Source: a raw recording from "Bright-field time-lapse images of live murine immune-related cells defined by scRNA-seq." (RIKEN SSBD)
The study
The depositors filmed single live mouse cells, isolated each with an automated cell picker and profiled it by single-cell RNA sequencing, which gave its type. One set covers three cell lines (T cell, leukemia, hematopoietic progenitor); the other covers primary blood CD4+ T, CD8+ T and B cells.

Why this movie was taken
It is one of many recordings pairing a cell's label-free appearance over time with its sequencing-defined type; it was not chosen for any event and may be uneventful. This cell was typed as the leukemia line; the three lines were imaged as a mixture (inferred from the file name). Greyscale bright field, one focal plane, 20x objective, Nikon Ti2-E. There is no fluorescent marker: brightness is optical contrast and depends on focus. 30 frames, 1 min apart, 0 to 29 min. The field is a 32 x 32 µm crop, enlarged 4x to 0.08 µm per pixel, with fixed contrast and no frames dropped or averaged. The crop appears re-centred on the cell in each frame (inferred), so travel across the dish cannot be read. Any other cell in view is of unknown type. No treatment, stimulus or control is recorded; medium, temperature and substrate are unknown.

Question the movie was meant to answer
No specific question is recorded; what do this cell's shape, outline and internal contrast look like over 29 min, and do they change?

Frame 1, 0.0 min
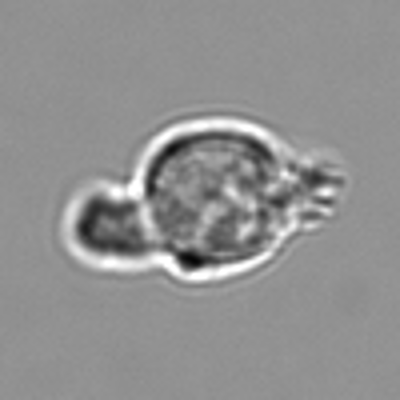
The subject is a single mouse leukemia-line cell, unlabelled, so contrast comes from refractive differences and focus. Cells like this have a large nucleus in a thin shell of cytoplasm, under a plasma membrane tethered to a contractile actomyosin cortex. In other leukocytes, cortical tension rounds the cell. Where the cortex weakens or detaches, pressure inflates a smooth bleb; where actin polymerises, the membrane is pushed into ruffles or fingers. No stimulus is recorded, so the recording probes the cell's spontaneous shape changes over 29 minutes.

The cell starts out strongly asymmetric. Its rounded body, about 12 µm across, holds mottled material that is probably nucleus and organelles, though no nuclear boundary can be traced with confidence. One side carries a smooth, blunt lobe roughly 6 µm wide with little internal texture, as expected of a large bleb or pseudopod that excludes organelles. The opposite side bears a tuft of fine, finger-like projections, which resembles a uropod with retraction fibres or microvilli.

This suggests a polarised, possibly migrating cell with the lobe leading, but one frame cannot show direction. A pale line crosses the lobe's base; it could be a constricted neck, or the border of a small attached cell or fragment. Whether the lobe changes along with the body should help decide.

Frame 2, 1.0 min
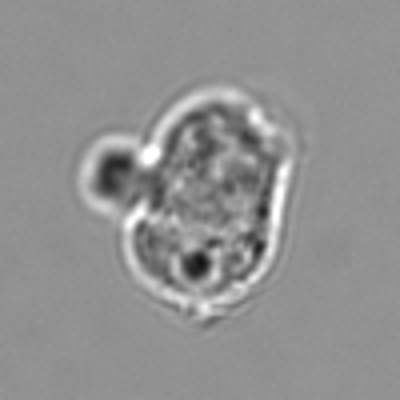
The cell has reorganised its surface within a minute, which is fast enough for cortical contraction and pressure-driven flow of cytoplasm. The body is now elongated, roughly 13 by 17 µm, and bulges broadly beside the lobe. The lobe itself is shorter and rounder, with a sharply indented neck. The pale line across its base has given way to grey material that looks continuous with the body, which favours a protrusion of this cell over an attached neighbour. The outlined area, lobe included, stays near 200 µm² while the body grows and the lobe shrinks, as expected if some lobe contents returned to the body past a ring of contracted cortex; volume cannot be measured in one plane.

The finger-like tuft has gone from its former side, and only a small pointed tip remains at the end of the new bulge. The fingers may have retracted, or the cell may have turned, so the uropod reading is weaker. A dark, round body about 2 µm wide now stands out near that end, possibly a vacuole or droplet. The thinner rim may reflect some flattening or a focus change.

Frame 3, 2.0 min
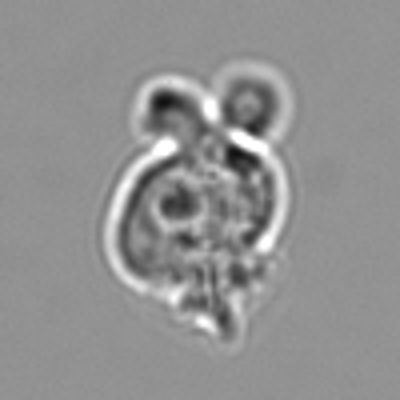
The cell has gone from one neck-bound lobe to two, side by side at one end, each about 6 µm across. The nearer one to the broad flank opens into the body through a constricted neck, as a pressure-driven bleb would. Its partner has a bright band across most of its base and a broad, soft rim, so it probably lies partly out of focus; the band could be old cortex left beneath detached membrane. Whether it is a new bleb or the earlier lobe displaced is unclear, since the cell may have turned between frames, and an attached fragment is not excluded.

Opposite the lobes, the smooth rim breaks into a ragged, tapering tail about 4 µm long. This restores some support for the uropod reading weakened at 1 min: cortical contraction at such a rear could push cytoplasm into weaker cortex in front, though travel is unreadable. The dark round inclusion now appears larger, irregular and more central, if it is the same one; rotation or focus could explain that.

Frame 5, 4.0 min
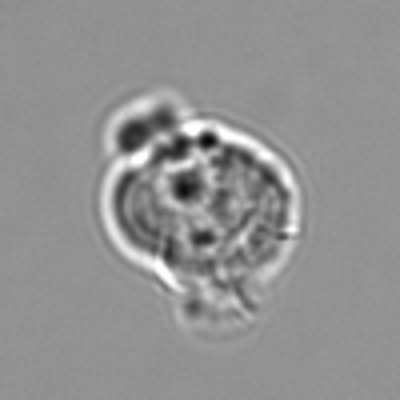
The cell is reabsorbing its lobes and becoming more compact. The lobe with the broad, soft rim is gone by 3 min, leaving only a faint film at its site, and its partner drops to a low cap by 3 min and remains one at 4 min. In other blebbing cells, actin and myosin reassemble under the bleb membrane and pull it back over a minute or two, which fits this speed. Retraction is therefore likelier than the attached fragment considered earlier, though a fragment could have drifted away. The body meanwhile widens to about 16 µm, as returning cytoplasm would allow.

The tail persists, so the cell keeps its long axis. It first shows lengthwise striations, then becomes a broad, soft-edged skirt with fine dark lines, probably folds of slack membrane or fibres.

The round inclusion and a smaller spot beside it hold similar relative positions throughout, which argues against much rolling since 2 min. Besides a vacuole or droplet, these could be nucleoli.

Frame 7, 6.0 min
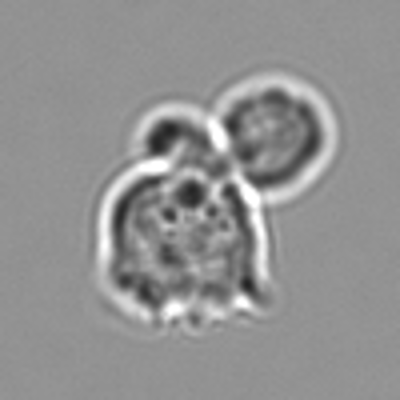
The cell has switched back from retraction to protrusion, so the compaction at 4 min was only one phase of a repeating cycle. By 5 min a broad shoulder bulges beside the surviving cap. By 6 min a round lobe roughly 8 µm wide, the largest yet, sits at that place behind a pinched base, while the body has slimmed to about 13 µm. Contraction of the body cortex probably drives cytoplasm through a weak spot into this bleb; the lobe's grainy interior suggests that it carries more than clear fluid. A second cell touching this one is possible, but the preceding shoulder and the gap in the bright border favour a bleb.

The ragged rear swings to one flank at 5 min, then lies opposite the lobes again as a blunt, fringed edge. Protrusions thus recur at one end, although the axis is flexible. The round inclusion now lies near the lobe bases with several smaller ones, which fits vesicles or droplets slightly better than nucleoli.

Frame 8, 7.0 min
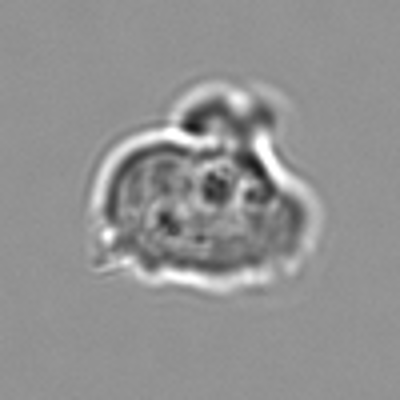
The cell has taken its largest lobe back in under a minute and spread sideways, from about 13 to 18 µm wide. The 8 µm sphere is gone and no loose body lies nearby, while a soft-rimmed bulge now fills the flank below its old site. Most likely the pinched neck relaxed and cytoplasm drained back into the body, with the bulge forming where the cortex yields next. A touching cell that drifted off is less likely, given the simultaneous widening.

A low, cleft cap remains on the lobe side, possibly the older cap beside the collapsed remnant of the large lobe. The fringed rear has gathered into a small point with a fine fibre at one corner, leaving a smoother, wavy margin, so polarity is still being rearranged rather than held.

The large inclusion now looks granular, with several dark points. If it is the same structure, a vesicle cluster fits better than one uniform vacuole, though focus could contribute.

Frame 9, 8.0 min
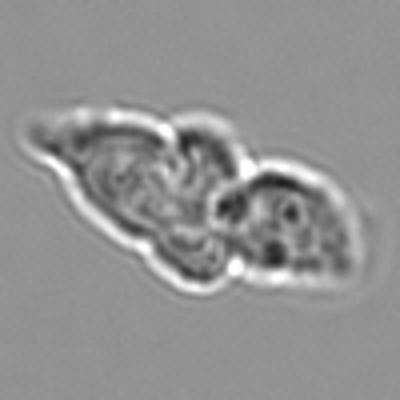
The cell has stretched from a compact body about 18 µm wide to a segmented, spindle-like form nearly 30 µm long. Paired indentations cut both flanks at two levels, with small bulges between them; the deeper pair leaves a waist about 8 µm wide. Opposed notches suggest rings of contracted actomyosin cortex, squeezing cytoplasm lengthwise and toward both ends. The cap is gone as a separate lobe, though one flank bulge may be its remnant.

One end tapers to a soft tip, while the other is broad. Crawling leukocytes can show such waists, but which end leads is unreadable.

Three dark inclusions, probably those seen at 7 min, now lie at the waist and in the smaller segment; the larger holds curved striations, perhaps folds of nucleus or membrane. Material has therefore been redistributed, with vesicles or nucleoli still possible. The outlined area grows too little to require a second cell, and the uneven, repeated constrictions make cytokinesis unlikely.

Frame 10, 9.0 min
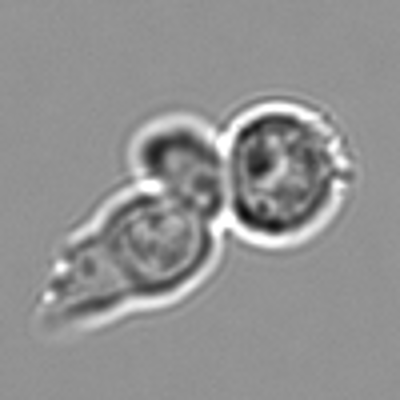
The structure now looks more like two touching cells than one segmented cell. A rounded body, about 9 by 11 µm, meets the elongated part along a nearly straight pale seam. Dark cortex-like margins flank much of the seam, and a deep notch marks each end, as when two membranes press together. My 8 min reading of a single cell squeezed at its waist is therefore weakened, and some earlier "lobes" may have belonged to a partner. A deeply constricted single cell remains possible, as do daughters still joined after division, though no mitosis was seen.

The rounded part carries a fringe of small projections opposite the contact and two dark inclusions, probably from the inclusion-rich segment at 8 min. The elongated part tapers away to a soft tip and contains a smooth-rimmed, grainy oval about 6 µm wide, plausibly its nucleus. Beside this, a blunt lobe about 7 µm wide bulges through a notch, so pressure-driven protrusion probably continues. The long axis has also swung, perhaps as one part pivoted around the other.

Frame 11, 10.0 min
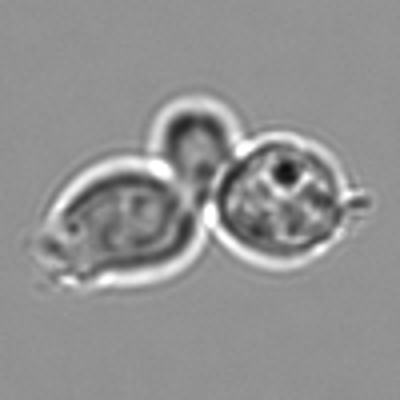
The pair still reads as two cells in contact, each rounding up, probably under its own cortical tension. The rounded partner has become nearly circular, about 10 µm across, and its flat contact face now bows outward, so the two surfaces press together less. The elongated partner has drawn in its tapering tip, shortening from about 17 to 12 µm. Each has its own convex, dark-margined outline and a ragged end pointing away from the contact, which suggests two separate polarities. This weakens my 8 min single-cell reading further but does not exclude it: the outlined area has stayed near 250 µm² since then, as it could if one cell were only constricting. Joined daughters also remain possible, and which cell was sequenced is unknown.

The blunt lobe has stretched to about 7 µm, and its base has narrowed to a wedge between the partners. A pale seam separates it from the round partner, whereas grey material links it to the elongated one, so it is probably a bleb from the elongated cell with a tightening cortical neck. A third small cell or fragment is not excluded.

In the round cell, the fringe has gathered into one short spike, perhaps a retraction fibre. Its large inclusion looks compact again, so the earlier change in its appearance may be partly focus.

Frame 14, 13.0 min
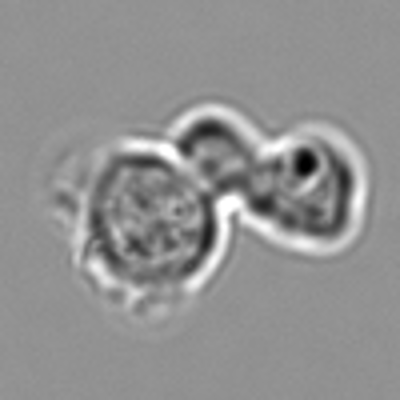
The blunt lobe has changed its apparent connection, from the elongated partner to the round, inclusion-bearing one. By 11 min the boundary between lobe and round partner has given way to continuous grey cytoplasm, and at 13 min the two form a dumbbell about 15 µm long, with a neck roughly 4 µm wide. A pale line still marks the lobe's other base, but grey gaps interrupt it, so the lobe is not clearly sealed from the neighbour either. A lobe that opens first to one body and then to the other is easiest to explain if all three are parts of one cell whose cortical constrictions shift. Two cells sliding over each other could look the same, and joined daughters remain possible. Contracted cortex probably maintains the neck.

The inclusion-bearing part loses its spike by 11 min and is smooth-rimmed by 12. Its dark inclusion stays distal to the neck, so not all contents enter the lobe.

The neighbour rounds to about 11 µm, perhaps through cortical tension. A finger-like flange appears along its margin at 12 min and is gone by 13, leaving a ragged fringe and thin film facing away from the contact.

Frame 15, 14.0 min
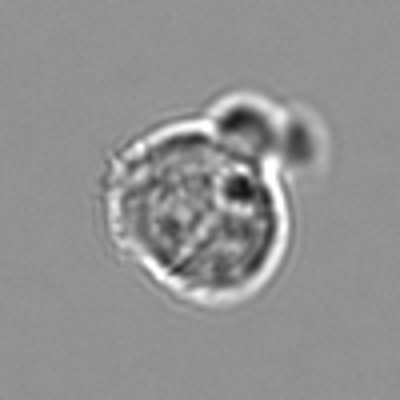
The two bodies have drawn together within a minute into one compact, nearly round mass about 14 µm across, with no neck or notch dividing it. The distal inclusion, ringed by a pale halo, now sits inside this mass. A relaxing neck would let cytoplasm and organelles flow back, which suits a single cell. However, the outlined area falls by about a fifth, from roughly 250 to 200 µm², so the structure has either thickened as it rounded or folded partly over itself. Two cells rolling into overlap would shrink the outline in the same way. A straight line also runs inward from the margin opposite the lobes toward the inclusion. It could be the flattened contact between two tightly pressed cells, or a fold of membrane or nucleus; it does not visibly cross the whole body.

A lobe about 5 µm wide remains near the inclusion, and a smaller, blurred one beside it probably lies out of the focal plane. Both could be blebs driven by cortical contraction. The opposite fringe is shorter and its thin film is gone, suggesting that these protrusions have been withdrawn.

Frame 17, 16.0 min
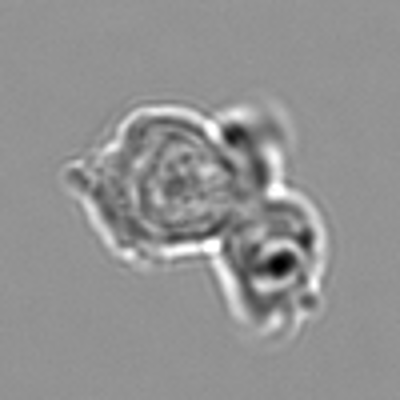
The mass has extended an inclusion-bearing compartment again, in two steps. By 15 min it draws out into a teardrop, with the dark inclusion near its tapering end. By 16 min that end has swollen to roughly 8 by 11 µm behind a notched neck about 7 µm wide. Cortical contraction around the neck, with cytoplasm pushed into the weaker end, would explain this sequence.

Grey material runs through the neck without a full seam, and the straight line is gone by 15 min, so a transient fold is likelier than a cell border. One repeatedly constricting cell is now somewhat favoured, though two pressed cells pulling apart remain possible.

Nested contours in the main body outline a probable nucleus about 7 µm wide. If so, the inclusion lies outside it, which favours a vacuole, droplet or ingested material over a nucleolus.

The older lobes persist at 15 min, then flatten and blur, perhaps retracting. The fringed end opposite them has narrowed to a small knobbed tip, resembling a uropod.

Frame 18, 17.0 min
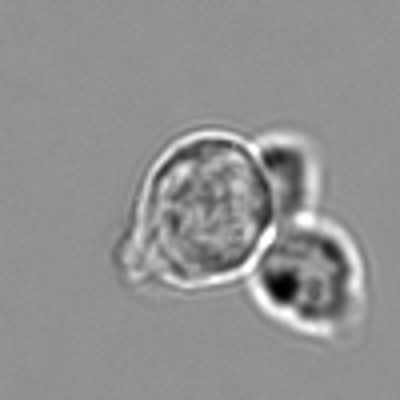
The main body has rounded up and partly closed off from the inclusion-bearing compartment, so two cells in contact are again possible, and the single-cell preference at 16 min is weakened. A dark, cortex-like margin now runs along the contact side, and a pale cleft cuts in from one edge where the neck was a minute ago. The cleft does not run the full length of the contact: farther in, grey material still abuts the body's margin, so a narrow link or a tightly pinched neck could still join the two. The body has gone from angular to a smooth oval about 10 by 12 µm, as cortical tension would produce.

The blurred lobe did not retract, as I had suggested; it is about 5 by 7 µm and appears to share cytoplasm with the inclusion-bearing compartment past a notch. The two probably form one bilobed part wrapped against the rounded body, like the dumbbell at 13 min.

The rounded body's knobbed tip has shortened into a crumpled tuft, perhaps folded slack membrane. The inclusion has lost its pale halo, probably through a focus change, and the nested nuclear contours are no longer traceable.

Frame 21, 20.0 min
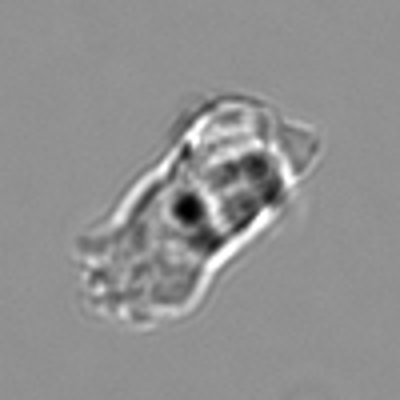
The cell has drawn in its side compartments and then stretched along one axis. By 18 min the dark inclusion lies in the main body beside the neck, while the compartment that held it has shrunk to about 6 µm. This apparent passage through the neck supports continuous cytoplasm and weakens my 17 min two-cell reading, although overlapping cells or a second, similar inclusion remain possible. By 19 min that compartment is gone and the outlined area has fallen by about a fifth, so material has thickened, folded or rolled out of view as well as, or instead of, draining back. A softer dark body lies deep in the compact mass at 19 min, but it matches the place of a second, smaller spot seen at 18 min, so the main inclusion cannot be followed with confidence. One lobe remains, with a blurred skirt on the opposite side.

By 20 min the cell is roughly 22 µm long, with a broad, ragged end and a thin, angular, nearly clear flap opposite. The flap resembles an actin-driven lamella rather than a round, pressure-driven bleb, suggesting a front opposite a uropod-like rear. A compact dark inclusion again stands out. The pale band between it and a dark-mottled region may be a nuclear edge or fold; a residual cell contact is not excluded.

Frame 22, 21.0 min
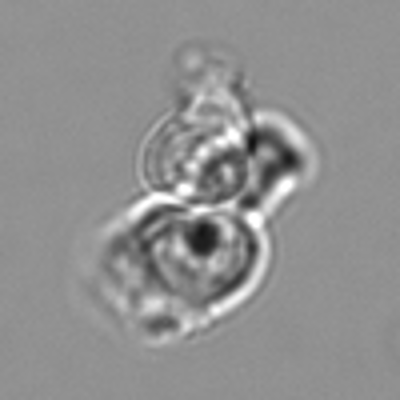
The structure has drawn apart within a minute into two rounded bodies, so two cells pressed together become more plausible again. A nearly circular body about 9 µm across now has its own fine outline, which meets the broader, inclusion-bearing body at a curved pale seam with a notch at its free end. The seam lies next to the inclusion, where the pale band was at 20 min, so that band could have been a contact or constriction rather than a nuclear edge. Toward the side lobe, however, the seam fades into grey, and the outlined area grows only modestly, so one cell with a tight cortical ring remains possible.

Each body has a ragged, blurred end facing away from the contact, fitting two separate polarities. The clear flap is gone; a dark-mottled lobe about 5 µm wide bulges beside the round body, probably a bleb, though its owner is unclear.

The inclusion now sits within an oval contour about 8 µm wide. If this is the nucleus, the inclusion may lie in it or above it, weakening my 16 min argument against a nucleolus.

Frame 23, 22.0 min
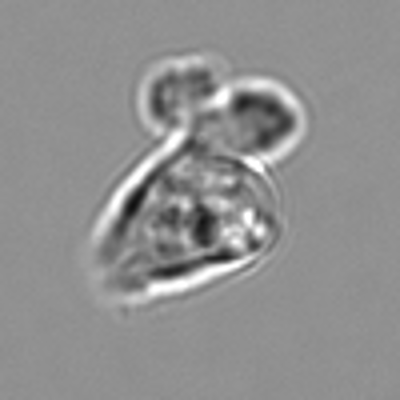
The structure has lost its division into two bodies and gathered most of its contents into one wedge about 15 µm long, carrying two rounded lobes. No seam crosses the wedge where the circular body met its neighbour a minute ago. A tight cortical ring could have relaxed and let cytoplasm drain back, or one body could have rolled beside or over the other. The total outlined area, lobes included, is almost unchanged at about 215 µm², so the material has been redistributed without clear thickening or overlap, which slightly favours continuous flow. Outline alone still cannot settle cell number.

The lobes, each about 6 µm wide, are probably pressure-driven blebs. The dark-mottled one persists, opening into the body through grey material, while the other occupies the former site of the ragged tuft, perhaps where slack membrane has inflated. Their broad rims suggest they lie partly out of focus.

The opposite end remains soft and tapered. The inclusion is now narrower, with smaller dark patches nearby, and its surrounding oval is untraceable, so its relation to the nucleus stays open.

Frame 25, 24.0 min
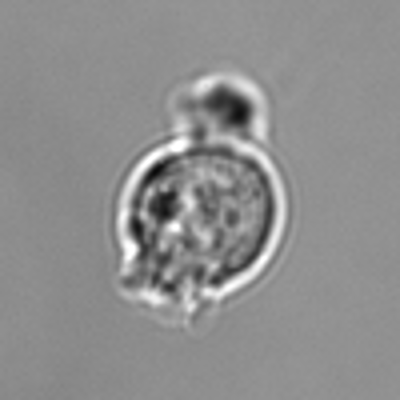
The cell has taken back, or lost from view, one of its two lobes and rounded its body, as rising cortical tension would do. By 23 min the wedge is a smooth oval and only a faint film remains where one lobe was; by 24 min the body is nearly circular, about 14 µm across. The outlined area drops by roughly one lobe's worth at 23 min, from about 215 to 187 µm², so the body thickened to absorb the lobe or the lobe slipped out of the focal plane. No seam crosses the body in either frame, so one cell is now modestly favoured over two, though overlap is not excluded.

The other lobe, about 6 µm wide, persists. At 23 min its bright rim looks closed and the body's dark margin runs beneath it, as expected of a tightly necked bleb, but also of a small attached cell or fragment. At 24 min it is blurred, with grey material at one side of its base that may be a narrow connection.

Opposite it, the almost smooth rear of 23 min breaks into a fringe with thin flaps, probably slack membrane or retraction fibres, restoring the lobe-to-fringe axis. The dark inclusion shifts by about 4 µm, from near the body's centre at 23 min to one flank at 24, which suggests that the body rolled or its cytoplasm flowed.

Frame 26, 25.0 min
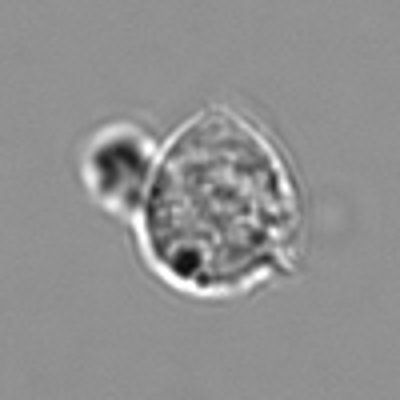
The cell has probably turned as a unit by about 80 degrees within a minute while forming a new point. The side lobe, dark inclusion and fringed margin have all shifted around the body in the same direction by similar amounts, so rotation explains their new places better than separate protrusions or internal flow. It also makes rolling a likelier cause of the inclusion's earlier shift to one flank.

The new point arises on what was a smooth flank, drawing the circular body into a drop about 15 µm long. Its thin pale rim suggests local thinning, perhaps by actin-driven extension. The fringe has largely withdrawn, leaving a notch and a short spike.

The lobe turns with the body, so it is firmly attached. However, the body's rim runs unbroken beneath it, so a small adherent cell or fragment gains weight against an open bleb; a neck out of focus remains possible.

The inclusion is now round, about 2 µm wide, and close to the margin with a smaller companion. This fits cytoplasmic vesicles or droplets better than nucleoli, although its sharper look may be focus.

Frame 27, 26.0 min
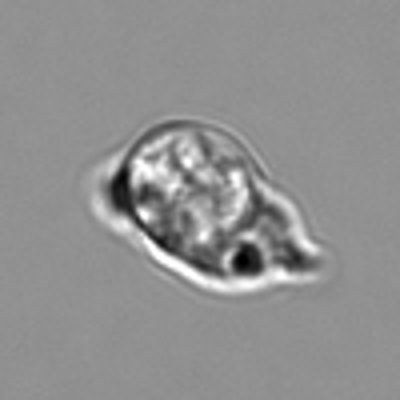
The cell has re-polarised from a drop into a tapered form about 19 µm long, with its former point absorbed into a smooth dome. A new tail, ending in two short prongs, extends where the notch and spike lay at 25 min. The side lobe has collapsed to a dark cap with a soft rim, while the tail and inclusion-bearing flank have filled out, so cortical contraction probably moved cytoplasm toward the tail. This weakens my 25 min preference for an adherent cell or fragment, although one could have slid partly under the body.

The inclusion has moved some 5 µm relative to the lobe's site, so internal flow or unequal rolling contributes, unlike the unit rotation before. It now sits outside a rounded, coarsely mottled compartment about 10 µm wide. If that compartment is the nucleus, a vesicle or droplet is favoured over a nucleolus; in polarised leukocytes, organelles often gather behind the nucleus. The compartment's curved border could instead be a contact between two cells, but the outline runs smoothly past it on one flank.

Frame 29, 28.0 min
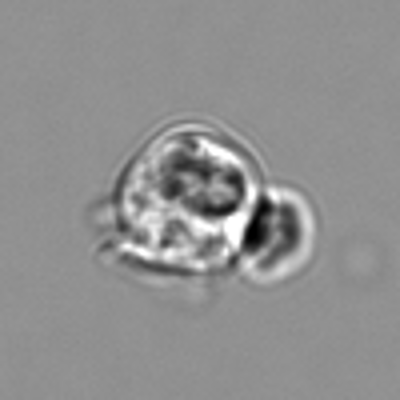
The cell first partitions its contents, then rounds back towards a compact body. At 27 min a pear-shaped compartment, about 9 µm long including its tapered tip, touches the main body through a narrow contact. It has its own fine outline and granular contents, so it could be a pinched-off tail, a partner cell or a fragment. By 28 min it is no longer separate, and a rounded lobe about 6 by 8 µm occupies that flank.

This lobe may be the same compartment rounded up by cortical tension. However, its dark base and broad rim match the cap seen at 26 and 27 min, which would then have swung around the body about 80 degrees per minute. The cap's collapse at 26 min was therefore probably incomplete, or only a change of view.

The main body, about 12 µm wide, now shows a dark-bordered oval roughly 5 by 7 µm, possibly the nucleus. The compact inclusion can no longer be identified, so neither its nature nor the cell number is settled. Short projections opposite the lobe restore the lobe-to-fringe axis.

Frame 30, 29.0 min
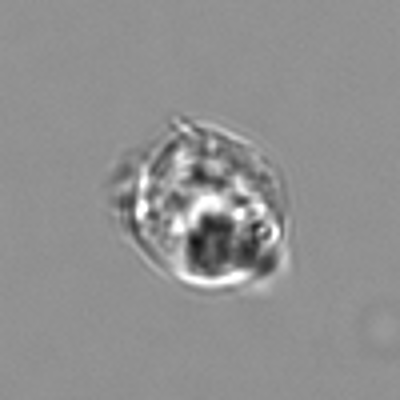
The cell ends the recording compact again: the side lobe no longer projects, and the body has rounded to about 12 by 14 µm under a mostly smooth margin, as cortical tension would produce. Cortical actomyosin may have pulled the lobe back within the minute, leaving the small soft bulge near its former base. Alternatively, the lobe rolled over or under the body: a dark patch backed by a broad pale crescent, much like the lobe's dark base and rim, now lies inside the outline. In that case nothing was reabsorbed. The outlined area falls by about a seventh in this minute, to about 130 µm², the smallest of the recording and about two thirds of its starting value. That fits either rounding into a thicker shape or overlap, with the change of focus contributing.

The dark-bordered oval is untraceable, so its reading as the nucleus stays unsupported; the patch could instead be that oval displaced. A ring-like body about 1 µm wide near the margin is probably a vesicle or droplet. A short paired spike and blurred fringe persist away from the lobe's site.

No seam crosses the body, but overlap could hide one, so cell number remains unresolved. Across the 29 minutes, protrusion and rounding recur without a lasting shape, with rolling probably contributing.

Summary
The movie shows a leukemia-line cell, or possibly two cells in contact, repeatedly reshaping over 29 minutes. In T cells, a contractile actomyosin cortex pressurises the cytoplasm and inflates blebs where membrane detaches (PMC7028084), and recovering cortex pulls blebs back (PMC4632591). That probably drives much of the change here, though no molecule was imaged. A smooth lobe opposite a fringe of projections marks the start. Lobes shrink by 4 min, an 8 µm lobe appears at 6 min, and it is gone at 7 min. At 8 min the structure stretches to nearly 30 µm with paired constrictions, then looks like two bodies at 9–13 min, with a lobe that opens first to one and then to the other. It is one compact mass at 14 min, partly divided again at 16–17 min, elongated at 20 min and in two bodies at 21 min. A two-lobed wedge follows at 22 min, rounding by 24 min. Apparent rotation at 25 min, a tail at 26 min and a compact, spiked body at 29 min follow. The outlined area swings from about 200 µm² to 270 (12 min) and down to 130 (29 min), so thickening, rolling or overlap must contribute.

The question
The movie answers the descriptive question clearly for shape and outline, and partly for internal contrast. The outline changes in nearly every minute: lobed and fringed (0 min), broad with a cap (7 min), round with lobes (14 min), wedge-shaped (22 min), compact (29 min). It settles into no lasting form. Internal contrast stays mottled, and dark inclusions change place and sharpness, but one focal plane cannot separate internal flow from rolling or defocus. No nucleus is traced reliably. Cell number is not resolved. The seams look like contacts at 9–10 min, but at 11–13, 16–18 and 21 min grey material interrupts them, unlike the bright line between two touching T-line cells in another recording; this modestly favours one constricting cell. Area does not decide: two other leukemia-line cells outline only 100–115 µm², a third about 200 µm² with similarly mobile protrusions. These features cannot safely be assigned to the sequenced cell.

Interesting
1. Seams and necks appear and vanish within a minute (9, 14, 21, 22 min), and one lobe switches its apparent connection between bodies (9–13 min). They could mark one cell with cortical rings that tighten and relax, or two adherent cells rolling over each other. Confidence in either is low. Membrane and nuclear dyes with z-stacks would count cells; bleaching a cytoplasmic dye on one side would test continuity.

2. Lobes often sit opposite a ragged fringe (0, 2, 14, 24, 28 min). This could be an unstable front–rear axis with a uropod-like rear. Confidence is moderate for the arrangement, low for its identity. The lobes are large: blebs in Arp3-depleted T cells average about 3 µm and expand and retract in well under a minute (PMC7028084), so ordinary blebs could come and go between frames here. Faster, uncropped tracking with live actin, myosin and uropod (CD44 or ezrin) markers would test it; inhibiting myosin II should reduce pressure-driven lobes.

3. A dark inclusion apparently crosses a neck (17–18 min), cannot be followed surely at 19 min because a second spot lies nearby, and later shifts relative to the lobe (26 min). It could be a vesicle, droplet, ingested material or nucleolus. Confidence that it is one object throughout is low. Lysosome, lipid and DNA dyes, imaged in 3D every few seconds, would identify and follow it.

